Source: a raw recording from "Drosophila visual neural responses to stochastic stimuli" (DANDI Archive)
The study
The authors image neurons of the motion-detection circuit in the optic lobe of living fruit flies by two-photon microscopy during visual stimulation. They alter ion channel expression in single cell types to ask how the timing of excitatory and inhibitory inputs sets the speed tuning of motion detection. Mi1 is one of the excitatory medulla inputs to T4, the direction-selective cell for moving light edges.

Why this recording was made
It is one of many, collected to measure the responses of individual cell types with and without manipulation. This is a female control fly, no manipulation listed (Mi1_GC6f). Mi1 neurons carry GCaMP6f (930 nm excitation), which brightens as calcium rises. One greyscale fluorescence panel; structures are not labelled. The clip is a 59.69 s excerpt (195 frames, about 0.31 s apart, each averaging 4 raw frames at a stated 13 Hz), so faster changes are blurred. The session used visual stimuli, but what was shown and when is not stored. Stripes or uniform flicker are probably stray stimulus light. Frames appear already motion-corrected, which can leave black margins and jumps. Smoothed by 1 px, fixed contrast; no bleaching correction; scale not recorded; orientation may be rotated or mirrored. It was not chosen for its content and may be uneventful.

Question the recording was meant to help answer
Does Mi1 calcium fluorescence change over time during a visual stimulation session, and if so, where and how fast?

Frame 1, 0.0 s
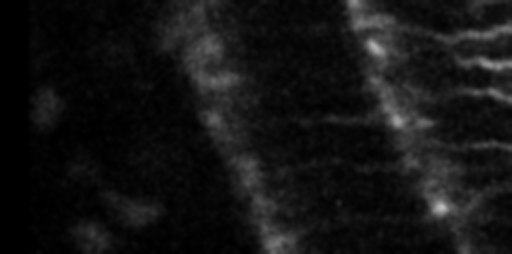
Mi1 neurons repeat once per column across the fly's medulla, so each one samples roughly one point in visual space. From other work, a Mi1 cell body sits in the outer cortex and sends a neurite into the neuropil, which arborises mainly in layers M1, M5 and M9/10. L1 conveys photoreceptor input through an inhibitory glutamate synapse. Brightening reduces that inhibition, so Mi1 depolarises, calcium enters, and its deep terminals release acetylcholine onto T4 dendrites. Because T4 compares inputs with different timing, how quickly Mi1 responds and recovers helps set speed tuning. GCaMP6f reports the calcium side of this signal, filtered by the sensor and here by frame averaging.

The two oblique bands are probably two of Mi1's arbor layers, where neighbouring columns' branches merge, and the thin parallel fibres between them are probably axon shafts crossing the neuropil. Wavier neurites leave one band, while faint rounded bodies lie beyond the other; they could be somata or terminals, so I cannot yet assign the layers.

Signal is modest and uneven, strongest in a few compact varicosities and neurites. A single frame cannot separate high calcium from more sensor, more membrane or better focus, so it serves only as a starting point, not a proven resting state.

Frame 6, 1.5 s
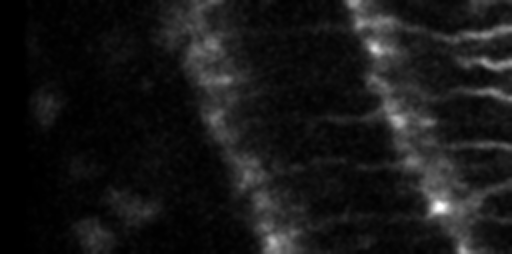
Mi1 arbors in many columns brighten together over these 1.5 s, by roughly 16% on average in both bands, so calcium may be entering many Mi1 cells at once. One varicosity, in the band that gives off the wavy neurites, gains almost half its starting signal. It rises by 0.6 s, slips back at 0.9 s, then reaches the top of the display range at 1.2 s and still touches it at 1.5 s, so the true peak may be hidden. The arbor just beyond it in the same band starts dim and nearly doubles.

If this is a response, voltage-gated calcium channels are opening in many columns, as a light increment covering many points in visual space would cause. Without stimulus timing, spontaneous activity is equally possible.

A change in focus also remains possible: the neurite beside the brightest varicosity becomes easier to trace as it brightens, and thin shafts elsewhere fade in and out. The rounded bodies disagree slightly, two gaining 10–20% while another loses about as much.

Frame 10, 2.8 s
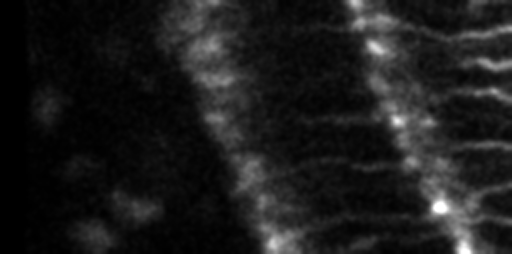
The rise across the Mi1 population continues after a brief shared dip. Both bands lose about 8% at 1.8 s, then climb to roughly 16–23% above their 1.5 s level by 2.8 s. The brightest varicosity follows the same course more steeply, returning to the display limit by 2.2 s and spreading to a larger clipped patch by 2.8 s. The arbor just beyond it almost doubles again and reaches the limit too, so this is not the response of one column.

A shared increase in excitation would do this, since depolarisation would open calcium channels in each cell's arbors. It would also explain why two rounded bodies gain signal (about 13% and 29%), although a third barely changes.

Tissue moving as a whole toward a brighter plane is the main alternative. A shaft segment between the bands becomes newly traceable as the arbors brighten, and the uneven gains, from a few per cent to almost double, fit new processes entering the optical section.

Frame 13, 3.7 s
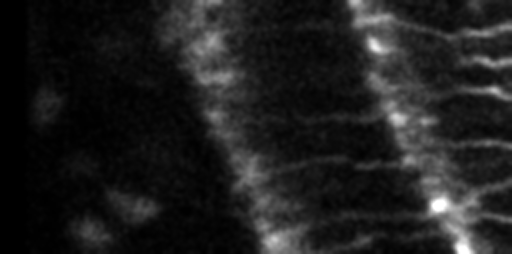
The shared Mi1 rise slows to a plateau, leaving M1-like and M5-like arbors alike about half brighter than at the start. Both bands gain another 8% or so between 2.8 and 3.7 s, most of it by 3.1 s. The brightest varicosity stays at the display limit throughout, and the arbor just beyond it is now about four times its starting signal. GCaMP6f signals usually fall substantially within about a second once calcium entry stops, so if this is calcium, channels in many columns are still opening.

Two of the rounded bodies have gained about half as well, which would fit calcium rising through whole cells, but another has not changed since the start.

By 3.4 s the neurite beside the bright varicosity can be traced almost into it, and two shafts between the bands look more continuous by 3.7 s. The tissue has therefore probably moved within the optical section, and a move to a brighter plane could account for part or all of the rise. Brightness alone cannot separate the two.

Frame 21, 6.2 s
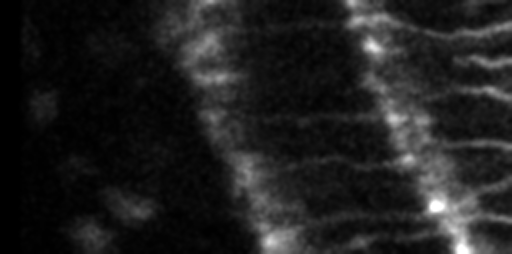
The Mi1 population holds a nearly steady, raised calcium signal through this interval, with both bands within about 4% of their 3.7 s level. The brightest varicosity stays at the display limit from 3.7 to 6.2 s; its saturated patch fluctuates slightly and is a little smaller at the end, too small a change to call recovery.

Continued depolarisation could hold such a plateau: in other work, Mi1 calcium peaks and then settles to a plateau during a 5 s light step (PMC6845231). Here the signal reached its level without an obvious overshoot, and tissue resting in a brighter plane would look the same. A varicosity rich in sensor or membrane could explain why one spot is brightest, but not why many columns are raised. A shaft between the bands breaks up at 4.0 s and is continuous again by 4.6 s without a matching change in its neighbouring arbors, which fits small focus shifts.

This steadiness does not show that Mi1 activity is constant. Its responses to light are fast in other work, so brief or rapidly alternating depolarisations could be averaged away within each frame.

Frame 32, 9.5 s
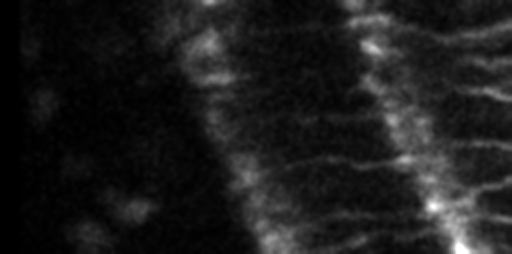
The Mi1 population keeps its raised signal until 9.2 s, then dims together by 9.5 s. In that single step M1-like arbors lose about 9%, M5-like arbors 13% and the rounded bodies about 9%, while the brightest varicosity loses at least 16% and its saturated patch shrinks to a small core. If calcium is falling, excitation has dropped across many columns, channels have closed and pumps are clearing the ion faster than it enters. A partial drop within about 0.3 s is compatible with GCaMP6f decay, though clipping hides when the brightest varicosity began to fall.

Focus is probably changing as well. The neurite beside that varicosity becomes easier to trace from 8.0 s, and one shaft between the bands is more continuous at 9.5 s, while the arbor just beyond keeps its signal. Such exceptions fit tissue tilting through the optical section better than one common input, but they do not rule out a shared calcium fall beneath it.

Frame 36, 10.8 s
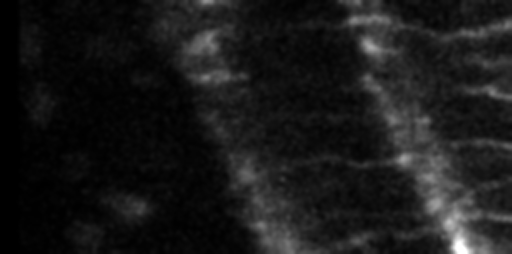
The fall that began at 9.5 s continues across the Mi1 population, so it was a sustained decline and not flicker. Both bands lose about another 14% by 10.8 s, and the rounded bodies lose a similar share, one of them about a third. The brightest varicosity falls below the display limit by 9.8 s and dims to a diffuse patch little brighter than its neighbours. If this is calcium, less excitation across many columns has let channels close while pumps and exchangers restore a lower level. A decline spread over at least a second is slower than GCaMP6f decay alone usually requires, so calcium entry would have to be tapering off.

The neurite beside the brightest varicosity fades too, as do two shafts, while the saturated arbor just beyond it does not dim at all and the varicosity where a shaft joins the band dims only slightly. That arbor's independence and the blurred outlines elsewhere suggest that a focal shift contributes, probably substantially, to a change that is nevertheless shared.

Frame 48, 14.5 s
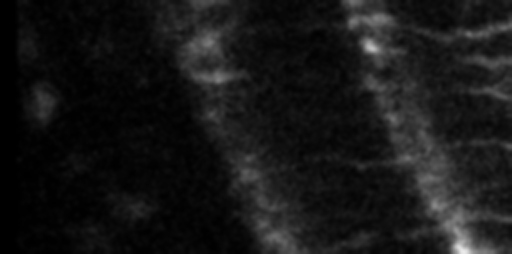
Mi1 arbors along the neurite-bearing band drift down together by about 10%, after a slight shared upturn near 12 s, probably because tissue is slowly moving through the focal plane as calcium settles. Several small varicosities there soften between 12.6 and 14.5 s. The one where a shaft joins the band loses about a third of its signal and sinks almost into its surroundings, and the arbor beyond the formerly brightest varicosity now starts to fade as well, about 3 s after the others.

Less depolarising input to these columns would let calcium channels close and dim the arbors over seconds. However, a varicosity in more distant columns stays bright, and the other band changes less. Neighbouring neurites diverge too, one easier to trace by 14.5 s and others fainter. The rounded bodies part ways most clearly: one almost doubles from about 11 s while two lose a quarter to a third. Such mixed signs fit tilt or focal drift better than shared visual input, and bleaching alone would not brighten anything. Independent calcium changes in single cells remain possible.

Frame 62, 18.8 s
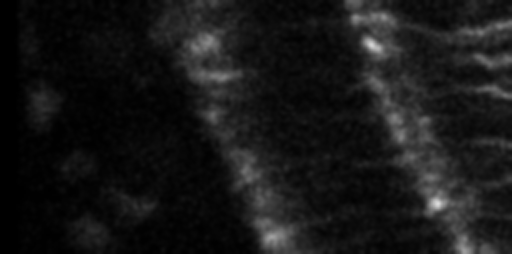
Mi1 arbors in both bands brighten briefly together, fade, then brighten again, with one varicosity in the neurite-bearing band showing it best. Both bands gain 11–16% by 16.0 s, lose about 16% from 16.3 to 18.2 s, then regain 16–21% within about 0.6 s by 18.8 s. The leading varicosity changes about twice as much. Shared depolarisation would open calcium channels in both layers of many columns at once, with pumps clearing calcium in between, and GCaMP6f could follow steps of this size.

The anatomy still favours a contribution from tissue movement. The neurite strongest at 15.1 s and the shaft joining the band fade, a different neurite becomes traceable at 16.6 s, and the arbor just beyond the leading varicosity dims steadily while the others rise and fall. Two rounded bodies emerge, so a new set of cells is probably entering the optical section. Those bodies lie on the side away from the wavy neurites, which should lead to the cell bodies. They are therefore probably M9/10 terminals, with the neurite-bearing band M1 and the other M5, though this rests on layout alone.

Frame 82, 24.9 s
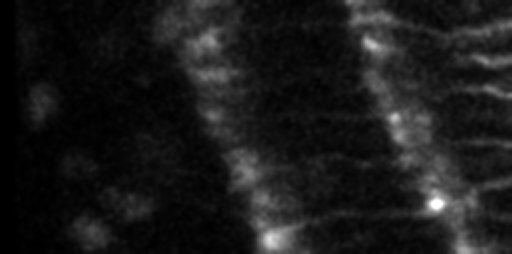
The Mi1 population brightens twice in this interval, and one cell does so along much of its length. By 19.4 s both bands are about a fifth above their 18.5 s level; they fall by 13% to 21.5 s, stay low through 24.0 s, then regain 13% by 24.9 s. One probable M1 varicosity follows the same course more steeply, reaching the display limit at 19.1–19.7 s and again from 24.6 s. A shaft leading from it toward a probable M5 varicosity, and that varicosity, rise and fall with it. Shared excitation could open calcium channels in many columns, with this cell the most strongly labelled or driven.

Neurites and arbors in other columns fade and sharpen together, however, so a focal plane moving back and forth remains possible. The return of the same fine processes with crisper outlines favours a large focal contribution.

The probable M9/10 terminals join in unevenly. Several gain a third to two thirds between 18.2 and 20.3 s while one changes little, and one rises sharply again by 24.9 s. Greater output to T4 is possible, but the same shift in focus would produce it.

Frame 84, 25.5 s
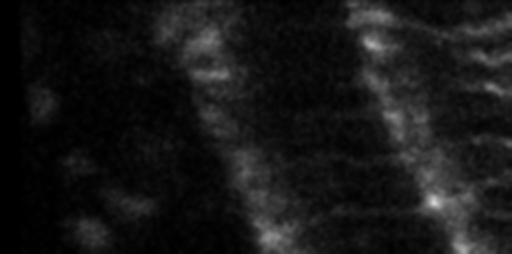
The Mi1 population loses signal together within about 0.6 s, about 12% in the probable M1 arbors and 16% in M5. The cell that had brightened along its length falls furthest. Its M5 varicosity loses about a third, clearly by 25.2 s; its M1 varicosity shrinks but stays at the display limit then, and falls below it by 25.5 s, so clipping means this order need not be real. If calcium is falling, channels have closed in many columns and pumps are clearing the ion, at a speed GCaMP6f decay allows.

Movement out of the focal plane explains much of the scene. By 25.5 s, neurites of neighbouring columns break into short segments and the neurite nearest the bright varicosity fades, whereas a calcium fall should dim each process without fragmenting it. The arbor just beyond that varicosity does not dim. The probable M9/10 terminals lose about 13% overall, one of them falling back from its 24.9 s level without recovering. The changes are shared, so they are weak evidence that this one cell depolarised alone.

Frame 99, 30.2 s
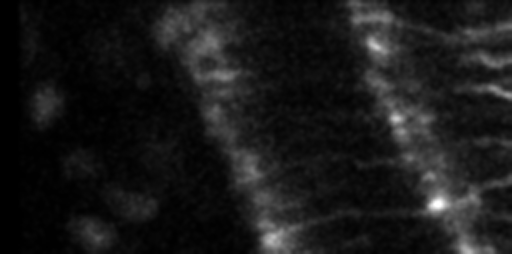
The Mi1 cell with the brightest probable M1 varicosity regains its signal almost at once, loses it again more slowly, then recovers by 30.2 s. By 25.8 s, one frame after the low, its M1 varicosity is back at the display limit and its M5 varicosity has gained about half. Both then decline, the M1 varicosity losing about 40% to sink nearly to its neighbours' level at 28.3 s, before a rise over the next two seconds restores a saturated M1 varicosity and a continuous shaft. Other columns follow with smaller changes, falling about 10% and then regaining 15–20%. Shared depolarisation could close and reopen calcium channels on this schedule.

Not every arbor keeps step, however. The cell's neurite is clear at 26.5 s, almost lost at 28.6 s and clear again at 30.2 s. Two small varicosities nearby condense from haze into compact spots from 28.6 s, while the M1 arbor just beyond the bright cell does the reverse, brightest at 27.7 s. Such trading of detail suggests the tissue left a focal plane and returned. The probable M9/10 terminals split during the fall, one gaining about a quarter as another loses as much, so common output to T4 is not evident then.

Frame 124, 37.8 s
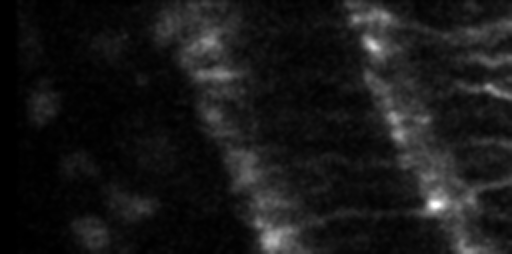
The Mi1 cell with the brightest probable M1 varicosity flickers around a high level over these seven seconds, ending close to where it began. Its M1 varicosity is low from 32.0 to 32.6 s, returns to the display limit in one frame at 32.9 s, drops again at 33.2 s and is strong by 33.8 s, with shorter dips later; its probable M5 varicosity follows. Arbors in other columns move the same way by smaller amounts, both bands gaining 7–11% at 32.9 s and losing 8–9% at 33.2 s. Shared excitation that opens and closes calcium channels could produce this, and GCaMP6f is fast enough for partial steps of this kind.

However, the attached neurite also breaks into segments at 32.6 s and rejoins afterward, while a neurite in another column stays clear. Brief tissue movements therefore probably contribute. The cell's repeated return to a similar bright level also fits a sensor-rich varicosity moving in and out of focus.

No lasting rise appears in either band. Among the probable M9/10 terminals, one fades gradually while another is brighter around 33.8–35.4 s, so sustained output common to many columns is not evident.

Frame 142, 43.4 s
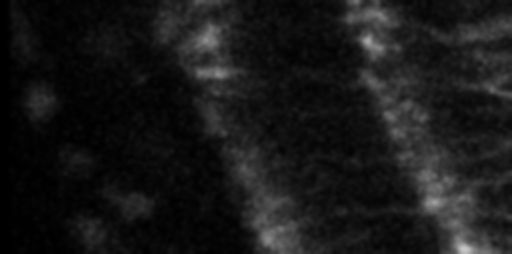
The Mi1 population dims over about four seconds, losing about 15% in the probable M1 and M5 arbors between 38.8 and 43.4 s, and the cell with the brightest M1 varicosity loses most. That varicosity is strong at 38.2–38.8 s, drops by 39.7 s, partly recovers at 40.6–40.9 s, then declines to a patch little brighter than the surrounding arbors at 43.4 s. Waning calcium entry across many columns could do this, but a fall this slow is not set by GCaMP6f decay alone.

Tissue movement probably accounts for much of it. At 43.4 s the cell's neurite and shaft almost disappear, while M1 varicosities in other columns and several neighbouring neurites blur too; the shifted alignment margin also suggests the brain moved. The M1 arbor just beyond the fading cell brightens meanwhile.

Two probable M9/10 terminals fade, one by more than a third, while another gains slightly, so a common fall in output to T4 is not established. The diffuse endpoint resembles 10.8 s, which again fits this sensor-rich varicosity leaving focus.

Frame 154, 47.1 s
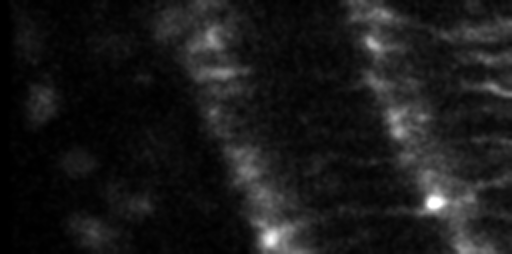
The Mi1 population regains signal abruptly after about three low seconds, with the brightest probable M1 cell rising most. Its M1 varicosity is blurred at 44.0 s, stays modest through 45.8 s, firms up slightly by 46.8 s, then reaches the display limit in the single step to 47.1 s. Its probable M5 varicosity gains about two thirds in that step. Both bands brighten by about 10% at the same moment. Depolarisation opening calcium channels in many columns could do this, and GCaMP6f can rise that fast.

However, the cell's shaft and neurite become continuous again, neurites of other columns sharpen, and haze in a nearby M1 column condenses into compact spots, while the M1 arbor beyond the bright cell dims slightly. The 24.9 and 30.2 s pattern has returned, so the brain has probably come back to that focal plane. A shared excitatory input could add to it, although the more distant arbors of both layers change little.

The probable M9/10 terminals brighten in the same step, two of them by about a fifth. That is what greater output to T4 would look like, but a common focal shift would also produce it.

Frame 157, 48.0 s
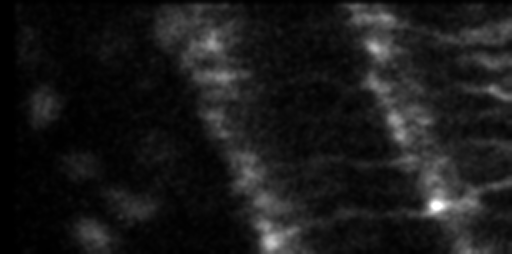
The probable M9/10 terminals keep gaining signal while the brightest Mi1 cell slips back. Two terminals rise by about a quarter between 47.1 and 48.0 s, and calcium there would promote acetylcholine release onto T4. The cell's M1 varicosity peaks at 47.4 s, then shrinks to a smaller saturated core by 47.7 s and is still reduced at 48.0 s, while its probable M5 varicosity loses about a fifth. If calcium is falling in those arbors, channels are closing and pumps are clearing it, at a pace GCaMP6f could follow.

Unlike the earlier losses at 25.5 and 43.4 s, the cell's neurite and shaft stay continuous from 47.4 s, clearer than at 47.1 s. That modestly favours a calcium decline in the arbors, although thin processes could be centred in a slightly different plane from the varicosities. Movement has not stopped: a neighbouring column's shaft gains continuity by 48.0 s, another's neurite fades after 47.4 s, and the alignment margin shifts. Terminals and arbors lie at different depths of the same tissue, so their opposite trends could also be tilt.

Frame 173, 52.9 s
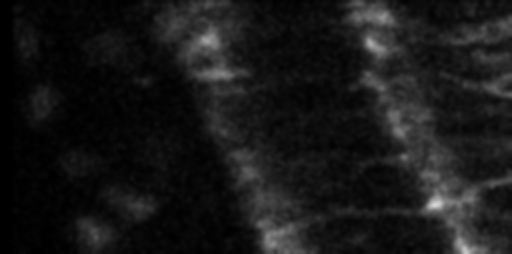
The Mi1 population peaks again near 49.5 s and then loses signal in two stages. At 49.5 s the brightest probable M1 cell has both arbors, its shaft and its neurite strong together, M1 varicosities in other columns are bright, and the probable M9/10 terminals stand about 10% above 48.0 s, as shared depolarisation along many cells would produce. By 50.5 s both bands and the terminals have each lost about 14%. They recover by 51.7–52.0 s, then fall again, ending about 14% (M1), 19% (M5) and 23% (terminals) below the peak at 52.9 s. The bright M1 varicosity follows, falling below the display limit by 52.6 s; its M5 varicosity recovers less and ends as a diffuse patch.

Waning excitation could do this, but a brief return to better focus fits as well. By 52.9 s the M1 arbor just beyond the fading cell has brightened by more than half, as it did at 43.4 s, and another column's neurite shows a clearer fork; these opposite changes again favour tissue movement. The shaft stays traceable, so some calcium decline remains possible.

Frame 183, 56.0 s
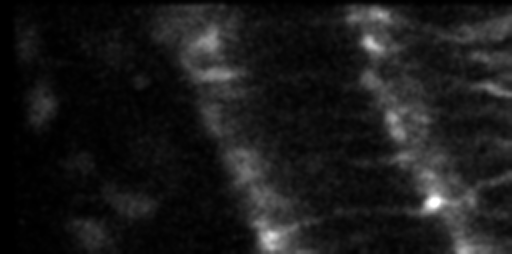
The Mi1 population fades for about two more seconds, then brightens by more than a quarter within about 0.6 s. The brightest probable M1 varicosity falls through 53.8 s and stays low, with small fluctuations, until 55.7 s before reaching the display limit at 56.0 s. Its probable M5 varicosity turns diffuse, firms slightly at 55.4 s, then brightens in the same step. Arbors in both bands gain about 27–31% between 55.4 and 56.0 s, so depolarisation reopening calcium channels in many columns could produce the rise.

The cell's shaft and neurite fade with the arbors and return with them, however, and haze in neighbouring M1 columns condenses into compact spots at 56.0 s. The M1 arbor just beyond is brightest at 54.5 s and dimmer by 56.0 s. This repeats the 47.1 s return, alignment shift included, so movement back to that focal plane is probably a main cause.

The probable M9/10 terminals fall and rise with the arbors. The four clearest each gain a quarter to a third between 55.4 and 56.0 s, though two remain below their 52.9 s level or only equal it. Stronger output to T4 is possible, but not separable from focus.

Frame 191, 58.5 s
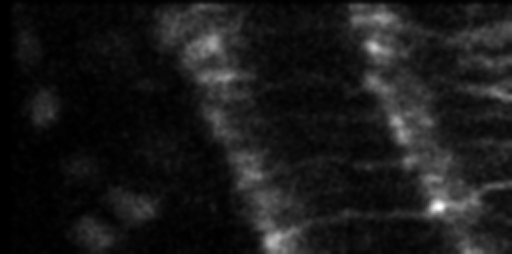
The Mi1 population dips and recovers again, with the brightest probable M1 cell leading. Both bands lose about 10% from 56.0 to 56.9 s, then gain 18–20% in one frame at 57.2 s. The M1 varicosity returns to the display limit in that step, fluctuates there through 58.2 s and is smaller at 58.5 s; its probable M5 varicosity roughly follows. The probable M9/10 terminals also brighten at 57.2 s, by about 15–35%. Shared excitation opening calcium channels in several columns could do this from input arbors to output terminals, and GCaMP6f could follow it.

The cell's neurite and shaft, however, grow more continuous from 57.5 s and stay clear at 58.5 s as both arbors ease, while a neighbouring column's shaft emerges. A moving focal plane therefore still contributes. The final easing, about 5–8% across both bands and the terminals, could include calcium clearance.

Mi1 fluorescence is thus changing within fractions of a second in many columns together, but without stimulus timing or a focus reference I cannot attribute these changes to visual responses.

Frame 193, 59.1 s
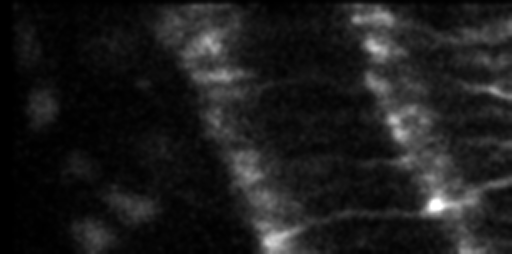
Mi1 arbors regain 11–12% across both probable layers within about 0.6 s, and the cell with the brightest M1 varicosity gains most, so its easing at 58.5 s was only a brief dip. The saturated patch in M1 widens at 58.8 s and stays broad at 59.1 s, while the M5 varicosity firms up along the branch that joins the shaft. Depolarisation reopening calcium channels in many columns could do this.

The cell's neurite argues for movement, however: its visible path bends at 58.5 s but runs almost straight into the varicosity by 59.1 s. Neurites do not re-route that fast, so a different depth is probably being sampled. A neighbouring M1 arbor also resolves into a ring of varicosities around a dim core, perhaps branches surrounding other processes of its column, while one shaft shortens and another appears. The probable M9/10 terminals rise by about 13% overall, in step with the arbors, which a common shift or greater output to T4 would both produce.

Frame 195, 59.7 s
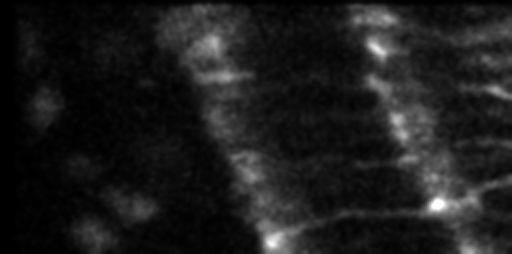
The Mi1 cell with the brightest probable M1 varicosity holds its signal to the end of the clip. That varicosity stays at the display limit, while its M5 varicosity condenses to a more compact spot and the shaft between them remains continuous. Continued calcium entry at both arbors could sustain this, but clipping in M1 would hide a modest change.

Tissue movement continues around it. The cell's neurite, nearly straight at 59.1 s, bends again by 59.7 s, and a more distant M1 varicosity sharpens while one faint shaft fades. The ring of M1 varicosities breaks into separate spots by 59.4 s and keeps only one clear side at 59.7 s, so I now doubt that it showed a column's architecture; it was probably a passing slice through branches at one depth.

The probable M9/10 terminals change little. The minute ends without a coordinated Mi1 response that can be separated from focus, although brief or small visual responses remain possible.

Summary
Mi1 neurons, one per medulla column, take brightness signals mainly from L1 and release acetylcholine onto T4. Depolarisation admits calcium, which GCaMP6f reports. I read the neurite-bearing band as M1, the next as M5 and the separate rounded profiles as probable M9/10 terminals; these are guesses from layout.

The population brightened together from about 1 s, reaching a plateau by 4 s with M1 and M5 arbors about half above their start, held until 9.2 s, then fell by about a quarter by 10.8 s. Smaller shared rises and falls followed, including dim spells at 43.4–46.8 and 53.8–55.7 s and abrupt returns at 47.1, 56.0 and 57.2 s. One probable Mi1 cell exaggerated these changes at both its M1 and M5 varicosities; the M1 arbor just beyond it often went its own way. Neurites and shafts appeared or fragmented alongside, so focal movement probably explains much of this; calcium changes may add to it.

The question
Yes, Mi1 fluorescence changes over time, and most arbors of both layers change together. The largest change is the early rise over about 3 s, with a fall over about 1.5 s from 9.2 s. Later shared steps of about 10–30% take one or two frames (0.3–0.6 s; 25.5, 47.1, 56.0, 57.2 s), and slower declines last two to five seconds (38.8–43.4 and 52.0–54.5 s). The terminals follow less consistently: after 46.5 s they rose by about 40% to 49.5 s, but near 11–14 s one almost doubled while others dimmed.

The movie does not establish that these are visual calcium responses. Bright periods after 30 s share one fine pattern and the dim spells another, brightness partly tracks sideways drift of the brain, and some processes change oppositely, all implicating focus. In another control fly's recording, columns brighten about twofold roughly every 10 s; no such cycle appears here. Stimulus timing is missing, display clipping hides peaks, and frame averaging could conceal brief responses.

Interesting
1. M1 and M5 arbors across the field rise and fall together, most strongly from 1 to 11 s. Either many columns shared an input, or the whole brain moved through the focal plane. That the change is shared is clear; confidence in calcium as its cause is low to moderate. Volumetric imaging with a calcium-insensitive red marker and timed flashes would decide.

2. One cell's probable M1 and M5 varicosities still change together after the population's common change is removed (correlation about 0.8). Depolarisation may spread through the whole cell, or its parts may share one depth. At 48.0 and 58.5 s the arbors dim while the neurite and shaft stay continuous, which mildly favours calcium clearance. Confidence in calcium coupling is low. Single-cell imaging with the same red marker would test it.

3. Two neighbouring M1 arbors behave differently. One repeatedly returns to a much higher signal than most neighbours; the one beyond it brightened about fourfold by 4 s, outlasted the others' fall by about 3 s, and later often brightened as they dimmed. They may differ in sensor, resting calcium, visual input or depth. The contrast is clear; its cause is not. Red-normalised or lifetime calcium imaging, with receptive-field mapping, would separate these.

